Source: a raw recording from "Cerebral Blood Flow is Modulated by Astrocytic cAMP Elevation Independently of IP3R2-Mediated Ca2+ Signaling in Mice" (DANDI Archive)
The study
Astrocytes wrap the brain's blood vessels. The authors ask whether raising astrocyte cAMP changes vessel diameter, and whether this needs calcium release through IP3 receptor type 2 (IP3R2). bPAC, a bacterial enzyme that makes cAMP under blue light, is expressed in mouse cortical astrocytes by AAV.

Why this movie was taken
One of many recordings comparing IP3R2 knockout and wild-type mice; not chosen for what it shows. Awake female knockout, 16 weeks, somatosensory cortex from above, one-photon macroscope. Albumin-mScarlet labels plasma, so surface vessels are bright; astrocytes, cAMP and calcium are not shown. Left: fluorescence. Right: smoothed change from the first 14 s (mid-grey none, white brighter, black dimmer; -5% to +5%). Bright lines along both walls mean widening, dark lines narrowing; one bright and one dark wall means movement. Blue light at 14.2-15.2 s; its leak may dim all vessels then. Clip 0-89.4 s, 150 frames, about 0.6 s apart, each averaging 3 raw frames; an excerpt of a longer recording. Small sideways shifts were corrected and broad brightness changes divided out; remaining slow, even brightening may be background bleaching. Scale not recorded.

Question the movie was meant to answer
Does the diameter of surface vessels change after the light pulse in a mouse lacking IP3R2, and if so in which vessels, in which direction and when?

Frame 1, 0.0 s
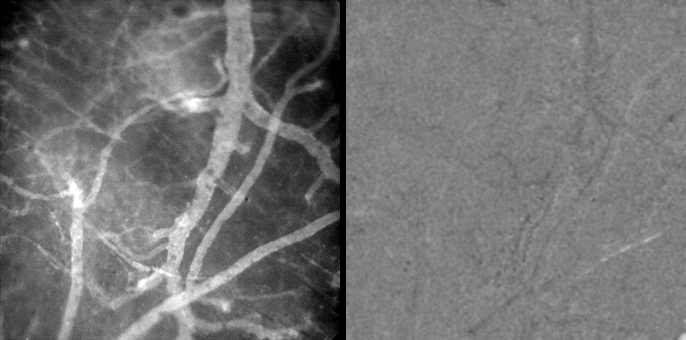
In this patch of somatosensory cortex, pial arteries feed blood into penetrating arterioles, and surface veins collect it again. Albumin-mScarlet fills the plasma, so the lumens show but the walls do not. The smooth, even-calibre vessel running beside the central trunk, and the diagonal one crossing its lower end, are probably arteries. The broad, grainy trunk with irregular tributaries is probably a vein, its mottling perhaps streaming red cells.

Arterial smooth muscle sets diameter through actin-myosin tone, which in awake mice fluctuates with neural activity, arousal and locomotion. Astrocytes, unseen here, cover deeper vessels with endfeet and lie beneath the pial surface. Blue light will make bPAC raise their cAMP; without IP3R2, their main store-release route for calcium is missing, so any vessel response would have to work largely without it. Veins have little muscle, so active changes are expected mainly in arteries.

For now the network is at rest, before the light, with most walls near their baseline position. The diagonal vessel has a faint bright line along part of its lower wall and a faint dark one along its upper wall further down, and the neighbouring smooth vessel shows weak paired dark and pale edges. These fit slight displacement better than widening, though small spontaneous tone changes remain possible.

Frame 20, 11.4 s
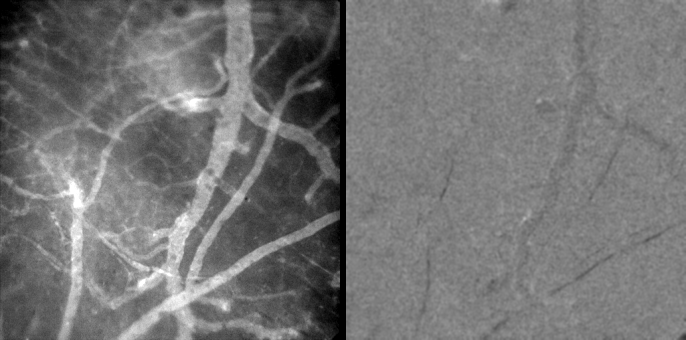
The arteries are oscillating in tone on their own, before any blue light. After a slight narrowing at 1.2 s, both walls of the diagonal vessel, the arching vessel and the vertical trunk it joins brighten from 3.6 s, the smooth vessel joins, and all four are about 8% wider by 4.8 s. They narrow by 6.0 s, and the smooth and diagonal vessels narrow again at 7.2 s. All widen by 9.6 s, then narrow by about 7% at 10.8 s, with both walls dark. By 11.4 s they are recovering, with thin dark lines left mostly on single walls.

This shared rhythm strengthens the arterial identification and adds the arching vessel and its trunk. The central trunk's walls show no matching cycle, as expected of a vein; its lumen only brightens faintly as the arteries narrow.

Smooth muscle probably contracts and relaxes under shared neural or arousal drive, or through intrinsic vasomotion. The roughly 5 s spacing rests on two widenings and the narrowings after them. Any response to light must outlast or exceed these swings, which evidently persist without IP3R2.

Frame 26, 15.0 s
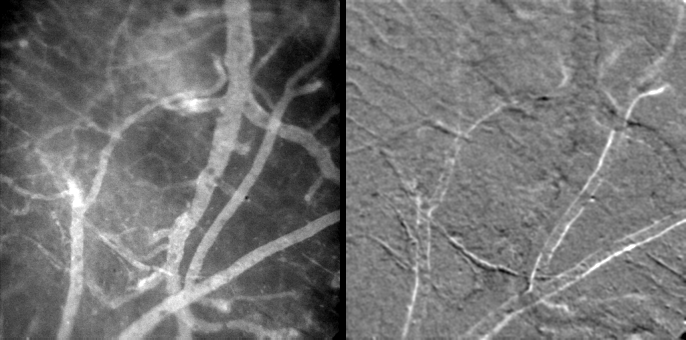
The arteries dilate again, and they start before the blue light. The smooth vessel leads, widening from about 12.0-12.6 s, and the diagonal vessel starts last. By 13.8 s all four arteries are 7-10% wider, the arching vessel and its trunk as much in proportion as the larger ones, although their walls look fainter. The widening reaches about 13% at 15.0 s with no step when the light arrives at 14.2 s. bPAC may now be making cAMP, but it cannot have triggered a dilation already under way.

The onset roughly fits the next turn of the earlier rhythm. Smooth muscle may also be relaxing under arousal or locomotor drive, because the cortex shifts from about 13 s: fine vessels across the field gain paired bright and dark edges, most strongly from 14.4 s. Locomotion is known to dilate cortical arteries in awake mice (PMC7556878). The displacement probably exaggerates the brighter wall of each artery, but it cannot brighten both. The central vein and its side branch show mainly dark or mismatched edges, so they give no clear sign of widening. Any light effect must be judged against this rising baseline.

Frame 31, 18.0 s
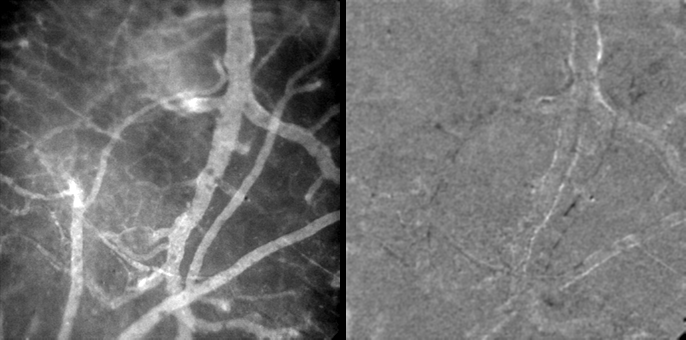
The arteries finish their dilation and quickly regain tone, while the vein begins to fill. All four are widest at 16.2-16.8 s, about 18% above their resting calibre. They hold that width while the paired edges on most fine vessels are fading, so the dilation was not just cortical displacement. Smooth muscle then contracts: more than half of the widening is lost by 17.4 s, and by 18.0 s most arteries are near baseline. Dark segments hint at slight narrowing of the smooth vessel, while the diagonal vessel keeps a faint residue.

The central vein's walls brighten in patches on both sides by 17.4 s, and more clearly at 18.0 s near its upper fork, indicating a widening of about 3-4%. With little muscle, it is probably distending passively as the extra arterial inflow drains, which fits the lag of about 1 s; refilling after compression as the movement ends is an alternative.

Astrocyte cAMP might have added to the peak, which is larger than the swings before the light, but part of the dilation predated the light and the recovery is rapid, so there is no sign yet of a sustained light response.

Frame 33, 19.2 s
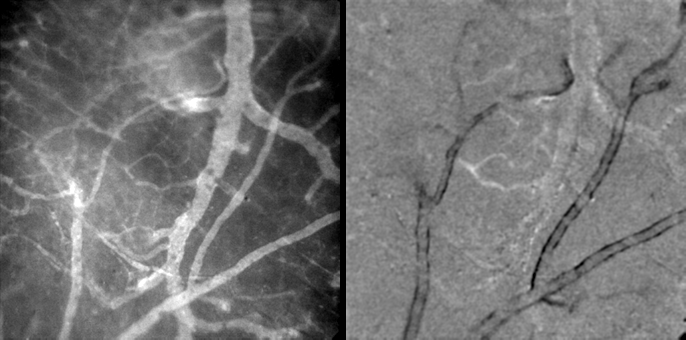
The arteries now constrict together, quickly and below their pre-light calibre. Both walls of the smooth and arching vessels and the trunk darken by 18.6 s, then deepen. The diagonal vessel lags, still partly wide at 18.0 s and dark along both walls by 19.2 s. Side branches narrow too. Paired dark walls on vessels of different orientation rule out displacement.

Smooth muscle is therefore contracting beyond simple recovery, 4-5 s after the light began. Astrocyte cAMP may be driving this without IP3R2, but a rebound after the arousal-like dilation fits as well; persistence will help separate them.

The central vein does not constrict: its bright edges fade while its lumen stays slightly pale. A fine branching vessel leading to it, probably a venule, brightens along its whole lumen, starting at its far end at 18.6 s. That suggests plasma-rich, red-cell-poor blood moving downstream, perhaps because arterial inflow is falling, though a focus shift could contribute.

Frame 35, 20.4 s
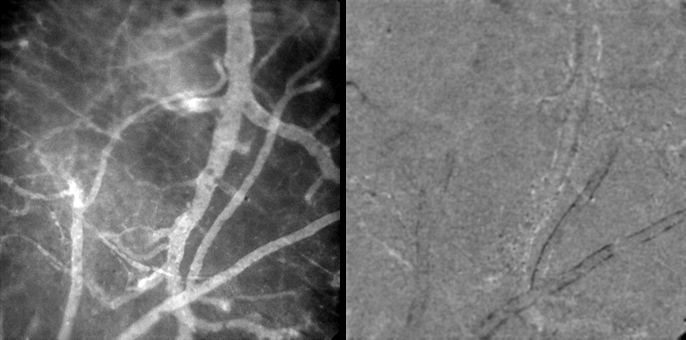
The arteries relax again within about a second, so the constriction was brief. The arching vessel and its trunk are nearly at baseline by 20.4 s. The smooth vessel recovers first at its upper end and keeps dark walls lower down, while the diagonal vessel, last to constrict, stays narrowed along much of its length. This staggered recovery suggests that smooth muscle tone is changing with slightly different timing in each branch. Such a short narrowing fits vasomotion or rebound after the dilation better than a sustained cAMP effect, although a brief light-triggered constriction remains possible.

The bright plasma in the venule moves downstream: by 19.8 s it has left the far twigs and runs as a thin stream along the near side of the central vein toward its upper fork, and by 20.4 s only a trace remains. This makes the focus shift I mentioned unlikely, and shows the trunk draining that way in largely unmixed streams, confirming it as a vein. Its faintly bright edges may be such plasma-rich streams or slight residual widening.

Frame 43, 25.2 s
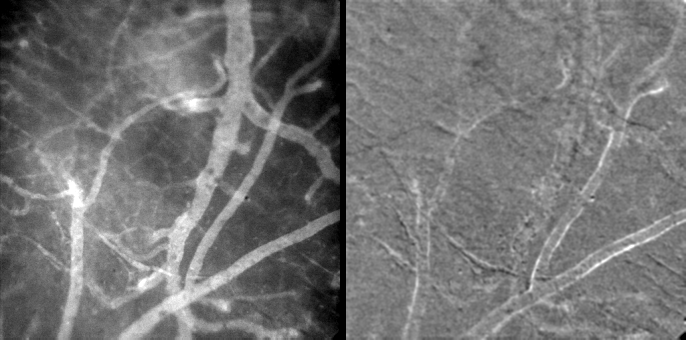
The arteries narrow briefly a second time, then dilate together about 10 s after the light. They recover to baseline by 21.0 s, edge slightly wider at 21.6 s, narrow by about 7% at 22.8 s, and then relax within two seconds: by 24.6 s both walls of the smooth and diagonal vessels are bright, and brighter still at 25.2 s, when the arteries are about 10% wider, with somewhat less widening in the arching vessel and its trunk. Fine vessels across the field gain paired edges again, as in the dilation that began before the light, so arousal or movement is probably relaxing smooth muscle here too. A delayed cAMP effect remains possible, but the arteries had already widened almost this much just before the light came on. The earlier spacing of about 5 s roughly holds so far, with less regular sizes.

During the second narrowing, the central vein and its side branch brighten across their whole lumens without bright wall lines, then fade by 23.4 s. The arterial lumens do not brighten with them, so venous blood was probably briefly richer in plasma, perhaps because reduced inflow changed how red cells were distributed.

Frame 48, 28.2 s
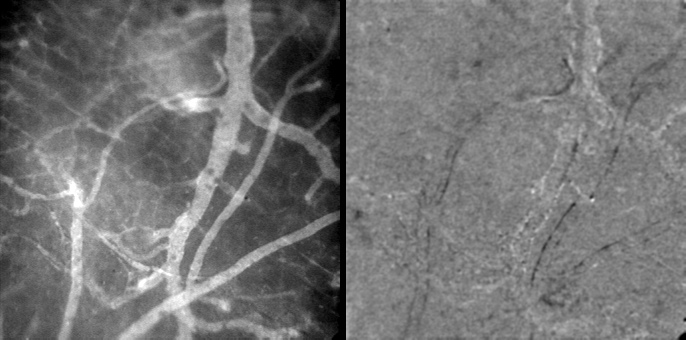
The arteries hold their dilation for about two seconds, then regain tone abruptly. Both walls of the smooth and diagonal vessels stay bright through 27.0 s, with weaker widening in the arching vessel and its trunk. By 27.6 s almost all of it is gone, the diagonal vessel keeping a trace longest, and by 28.2 s thin dark segments along these arteries suggest slight narrowing. The paired edges on fine vessels vanish at the same step, so the cortex probably settled as arousal or movement ended. Smooth muscle is contracting again, but a change in position or focus may make the fall look faster than it was.

The central vein widens slightly as the arteries narrow: both walls brighten around its upper fork from 27.6 s. This repeats the delayed filling after the first dilation and supports passive distension by arterial inflow. Another short dilation that reverses fully gives no evidence yet of sustained cAMP-driven relaxation.

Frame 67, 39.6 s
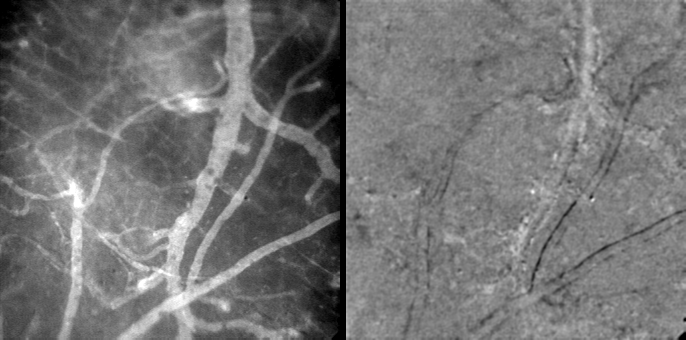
The arteries keep cycling through short changes in tone, then constrict together about 25 s after the light. Four small dilations of about 5-6% follow one another at 30.0, 33.0, 35.4 and 38.4 s, each nearly reversing or slightly overshooting before the next, so the rhythm has quickened to roughly 3 s. All four arteries take part. Fine vessels show displacement edges during each, so small repeated movements or arousal probably contribute, and they make some arterial walls look mismatched.

By 39.6 s smooth muscle has contracted by about 9%: both walls darken in the upper smooth vessel, the arching vessel and its trunk. The diagonal vessel is much darker along its upper wall than its lower one, so slight displacement probably adds to its narrowing.

The central vein does not constrict; its lumen has become slightly paler over this stretch and pales a little more at 39.6 s. Much of that slow rise could be background drift rather than plasma-richer blood. A slow cAMP effect could favour the constriction, but the preceding dilations argue against continuous narrowing since the light; its duration will be informative.

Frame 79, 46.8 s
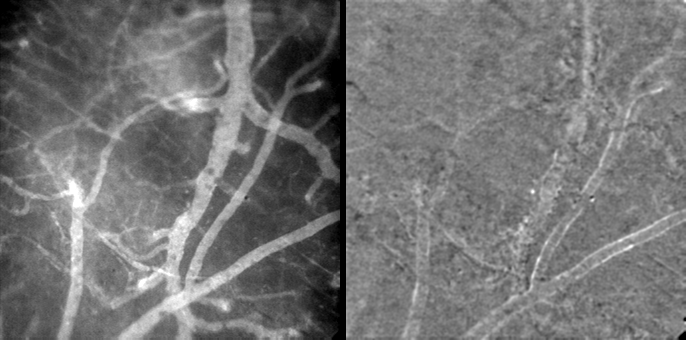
The arteries lose most of their constriction by 40.8 s, narrow again just as strongly, then dilate together about 31-32 s after the light. After a weak widening of about 3% at 42.6 s, smooth muscle contracts fully: at 43.8 s both walls of the arching vessel and its trunk are dark, and all four arteries are about 9% below baseline, matching the constriction at 39.6 s. In the lower smooth and diagonal vessels the upper wall is darker, so slight displacement adds to the narrowing there. Tone is already falling at 44.4 s, and by 46.8 s both walls of the smooth and diagonal vessels are clearly bright, with the trunk and arching vessel widened less. The cortex is still while this dilation starts; fine vessels show displacement edges only briefly at 46.8 s, so intrinsic vasomotion or arousal without much movement is likely.

As the first constriction ends at 40.8 s, a venule entering the lower central vein brightens along its lumen, then fades by 42.0 s. This repeats the earlier plasma-rich pulse after arterial narrowing and strengthens that link, though red-cell redistribution remains a guess.

Neither constriction lasts, so they give no evidence of sustained cAMP-driven narrowing.

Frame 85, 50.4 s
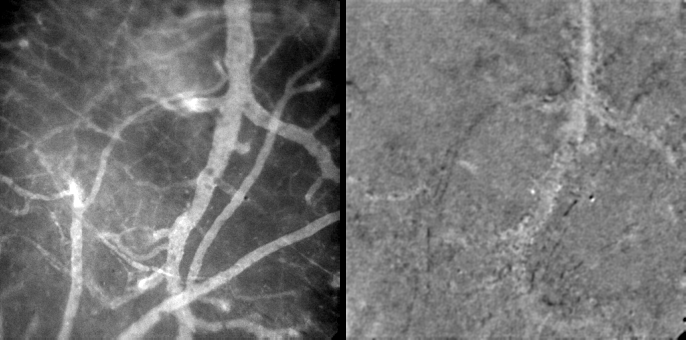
The arteries complete their dilation about 33-35 s after the light, then regain tone within about a second. Both walls of the smooth and diagonal vessels brighten to a peak around 48.0-48.6 s, and the arching vessel and its trunk join clearly. The displacement edges on fine vessels largely fade by 47.4 s while the arterial walls keep brightening, so smooth muscle is truly relaxing. The widening is still strong at 49.2 s, much weaker at 49.8 s and gone by 50.4 s, when thin dark lines suggest slight narrowing of the arching vessel and trunk.

As arterial tone returns, the central vein brightens across its lumen, most evenly above the fork, and its side branch follows. Delayed filling after the extra inflow may contribute, but brightening without distinct wall lines fits plasma-richer blood better.

This dilation lasts about four seconds and reverses fully, like the earlier ones. A late cAMP effect cannot be excluded, but spontaneous vasomotion or arousal is enough to explain it.

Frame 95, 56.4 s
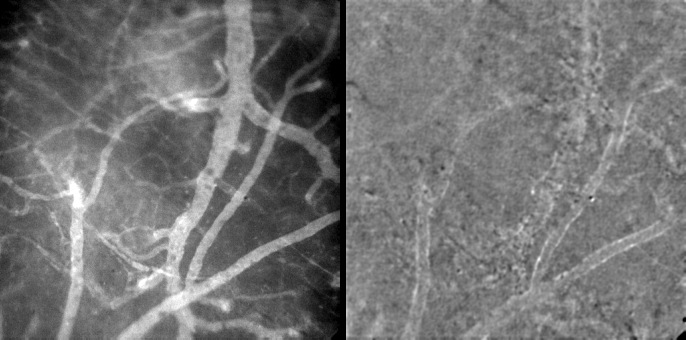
The arteries constrict briefly about 39 s after the light, then swing into another dilation within three to four seconds. After a slight narrowing at 51.0 s, tone rises again from 52.2 s and peaks at 52.8 s, when the smooth and diagonal vessels and the arching vessel are 11-13% narrower and the trunk about 8%. Both walls darken in all four, so smooth muscle has contracted throughout, with slight displacement adding to the darker walls. By 53.4 s the narrowing is already easing. Tone falls by 54.6 s, and by 56.4 s both walls of the smooth vessel, the trunk and much of the diagonal vessel are bright, and the arching vessel has widened about as much in proportion.

Few fine vessels show displacement edges at 56.4 s, so this dilation needs little cortical movement; intrinsic vasomotion or arousal without locomotion is plausible.

A venule twig beside the arching vessel, already bright as the previous dilation ended, is followed by its looping branches toward the mid-central vein at 51.0 s; the loop has mostly faded by 52.2 s, another probable plasma-rich pulse accompanying slight arterial narrowing. The vein's own brightening wanes without constriction. The repeated reversals still give no sign of a sustained cAMP response.

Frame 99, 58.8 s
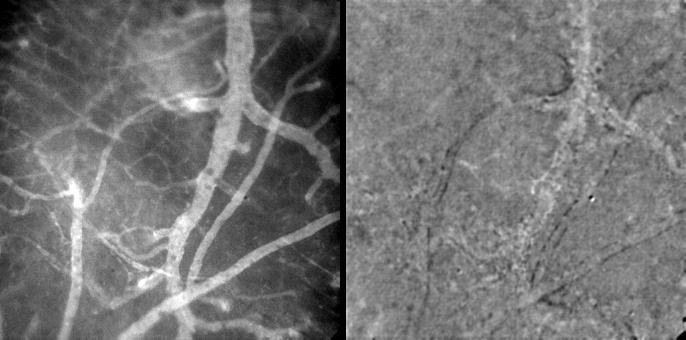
The arteries finish their dilation about 43 s after the light, then swing to constriction in just over a second. Both walls of the smooth and diagonal vessels, the trunk and, more weakly, the arching vessel are bright at 57.0-57.6 s. Most of this widening is gone by 58.2 s. By 58.8 s smooth muscle has narrowed the arching vessel and lower smooth vessel, whose walls are dark on both sides. The trunk and diagonal vessel darken mainly along one wall, so slight displacement probably contributes there.

The central vein and its side branch brighten across their lumens as arterial tone returns. A fine venule between the arching vessel and the vein brightens too, but faintly from 57.6 s, while the arteries are still wide. Plasma-rich pulses therefore need not wait for arterial narrowing, as I suggested; the preceding surge of inflow may also redistribute red cells.

Another complete reversal fits continuing vasomotion, not a lasting cAMP effect.

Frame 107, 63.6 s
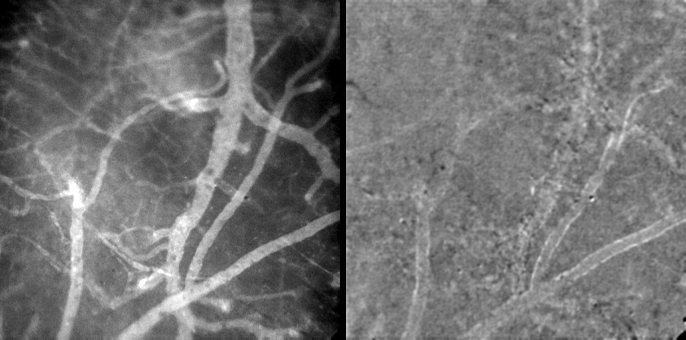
The arteries constrict twice more with a weak dilation between, then dilate together about 49 s after the light. Narrowing persists at 59.4 s, gives way to a widening of about 4% in all four at 60.6 s, and returns by 61.8 s. Both walls of the diagonal vessel are then dark, so its smooth muscle has contracted, while the smooth vessel darkens mostly along one wall, leaving some displacement possible. Tone falls within about two seconds: by 63.6 s both walls of these two vessels and the trunk are bright, with weaker widening in the arching vessel. Their lumens also brighten, as expected if a deeper plasma column adds fluorescence. Few fine vessels show displacement edges, so intrinsic vasomotion or arousal with little movement is likely.

The bright plasma in the fine venule spreads through its looping branches to the central vein by 59.4 s and has cleared by 60.6 s, which fits downstream transit. The vein's lumen stays pale during the second narrowing and fades at 63.0 s as the arteries dilate.

The cycling still shows no sustained cAMP effect.

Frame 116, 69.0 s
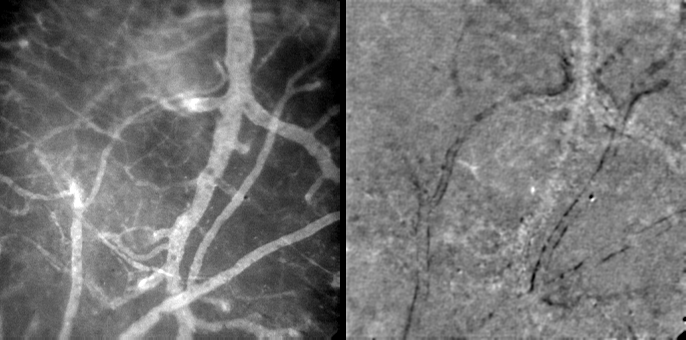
The arteries complete one of their strongest dilations, about 50-53 s after the light, then swing to constriction within two seconds. Both walls of the smooth and diagonal vessels, the trunk and the arching vessel keep brightening until 67.2 s, when the arteries average about 15% wider than baseline, the most since the dilation around the light. Some fine vessels show dark displacement edges around 66.6 s, late in this slow rise, so arousal or movement may contribute but did not clearly start it. By 68.4 s only the diagonal vessel keeps a trace. At 69.0 s both walls of the smooth vessel, arching vessel and trunk are dark, while the diagonal vessel again lags, its narrowing fainter and patchier. A thin vessel running up from the arching vessel brightens and then darkens with them, so it is probably an arterial branch.

As tone returns, the central vein's lumen pales around the fork. Curved venules entering its lower part are brightest at 68.4-69.0 s, and the fine twigs beside the arching vessel brighten strongly at 69.0 s while the loop they feed is still dark, another probable plasma-rich pulse beginning upstream.

The dilation's late onset and full reversal fit vasomotion better than a cAMP effect.

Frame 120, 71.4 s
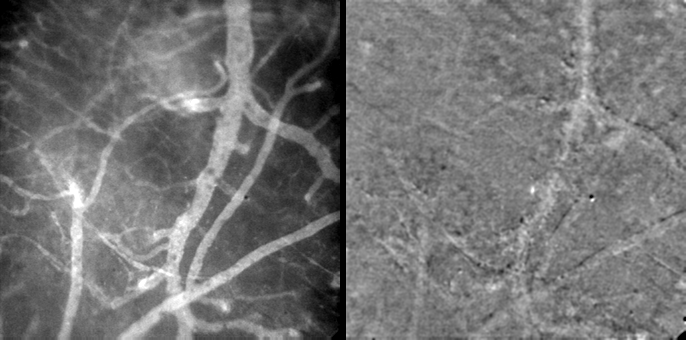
The arteries reach the peak of their constriction about 55 s after the light began, then relax within roughly a second. The relaxation spreads unevenly. At 69.6 s only the arching vessel is easing, while smooth muscle in the smooth vessel holds both walls dark and the diagonal vessel, late again, now darkens along both walls. The upper end of the smooth vessel recovers next, by 70.2-70.8 s, ahead of its middle part and the diagonal vessel. By 70.8 s much of the narrowing is gone elsewhere. This repeats the order seen after the first post-light constriction, so branches may differ consistently in the timing of their tone. At 71.4 s the remaining edges are mostly on single walls, and fine vessels gain displacement edges, so the cortex is probably shifting again; the diagonal vessel's pale lumen is not clear widening.

The plasma-rich pulse moves from the twigs through the looping venule to the central vein by 69.6 s and has cleared by 70.2 s. The vein stays pale without constricting clearly.

Such a brief constriction still gives no sign of a lasting cAMP effect.

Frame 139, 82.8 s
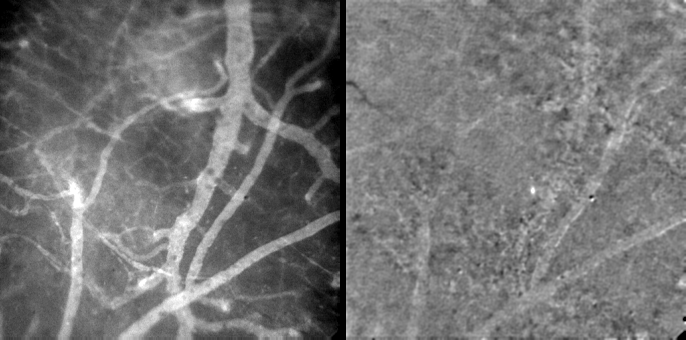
The arteries dilate strongly about 59-60 s after the light, constrict clearly, then dilate twice more weakly. At 73.2 s both walls of the smooth and diagonal vessels and the trunk are bright, with some fine vessels showing slight displacement edges, and the arteries are about 12% wider at 73.8 s. By 75.0 s this is gone. At 75.6 s smooth muscle has contracted: both walls of the smooth and arching vessels and the trunk are dark and the arteries average about 8% narrower, while the diagonal vessel darkens mostly along one wall. The dilation at 79.2 s is only about 4% and nearly absent in the trunk; after a slight narrowing at 80.4 s, another begins by 82.8 s. Both come with little displacement, which favours intrinsic vasomotion.

The twigs beside the arching vessel brighten at 75.6 s and the looping venule at 76.2-76.8 s, clearing by 79.2 s: another probable plasma-rich pulse, again beginning as the arteries narrow. The central vein's lumen pales at 75.0 s as arterial tone returns, then varies without constriction, fading somewhat by 82.8 s.

Arterial tone thus keeps reversing more than a minute after the pulse, with no lasting shift attributable to cAMP.

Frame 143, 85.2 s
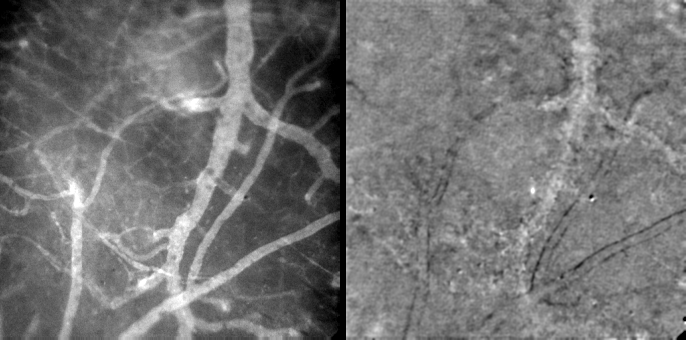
The arteries complete their latest dilation about 70 s after the light, then swing to constriction in just over a second. The weak widening at 82.8 s was still building: by 84.0 s both walls of the smooth vessel and trunk are bright, with weaker widening in the arching vessel and paler lumens. Few fine vessels show displacement edges, so vasomotion or arousal with little movement is likely. Most of the widening is gone by 84.6 s, and by 85.2 s smooth muscle has contracted, darkening both walls of the smooth, diagonal and arching vessels. The upper walls of the smooth and diagonal vessels are darker, so slight displacement probably adds.

The diagonal vessel does not lag this time, which weakens my suggestion of a consistent order among branches.

The central vein and its side branch pale across their lumens from 84.6 s, before clear arterial narrowing, so the preceding inflow probably contributes, through filling or red-cell redistribution. This full reversal again gives no sign of a lasting cAMP effect.

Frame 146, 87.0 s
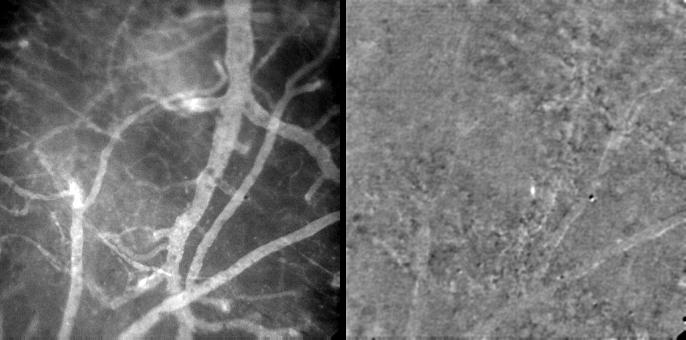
The arteries hold their constriction for about another half second, then relax into a weak, uneven dilation about 73 s after the light. At 85.8 s both walls of the smooth and diagonal vessels are still dark, while the trunk is already easing. By 86.4 s the narrowing has mostly gone, leaving dark lines mainly on their upper walls. At 87.0 s both walls of the upper smooth vessel are faintly bright, so smooth muscle there has relaxed past baseline. Its lower part is bright along one wall and dark along the other, which suggests displacement, and the paler lumens of the diagonal vessel and trunk only hint at widening.

The looping venule brightens at 85.8 s, keeps only its end near the central vein bright at 86.4 s, and has cleared by 87.0 s: another probable plasma-rich pulse moving downstream. The vein's pale lumen fades by 86.4 s without constriction.

Tone is still reversing within seconds, with no sustained cAMP effect apparent.

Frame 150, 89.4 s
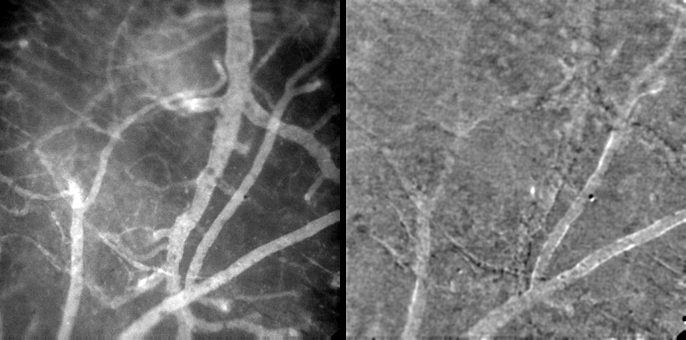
The arteries dilate once more as the clip ends, about 75 s after the light. The weak widening changes little through 88.2 s, when fine vessels and the venules near the central vein suddenly gain paired bright and dark edges, showing that the cortex has shifted. Smooth muscle relaxes mainly after that: both walls of the smooth and diagonal vessels brighten by 88.8 s and more by 89.4 s, with clear widening in the trunk and less in the arching vessel, about 8% on average and still rising. Here displacement leads dilation, which suggests movement or arousal as the driver; before the light, the slow start of the dilation came first. The central vein shows mismatched edges and no clear widening.

Over the whole clip, the arteries without IP3R2 dilate and constrict repeatedly, starting before the light, while the vein mostly changes passively. The largest dilation and the deepest constriction both fall within 5 s of the light. A cAMP contribution to either is therefore possible, but the dilation began too early to be caused by the light, and swings nearly as large recurred up to a minute later. A small or slower effect would need repeated trials and no-light controls.

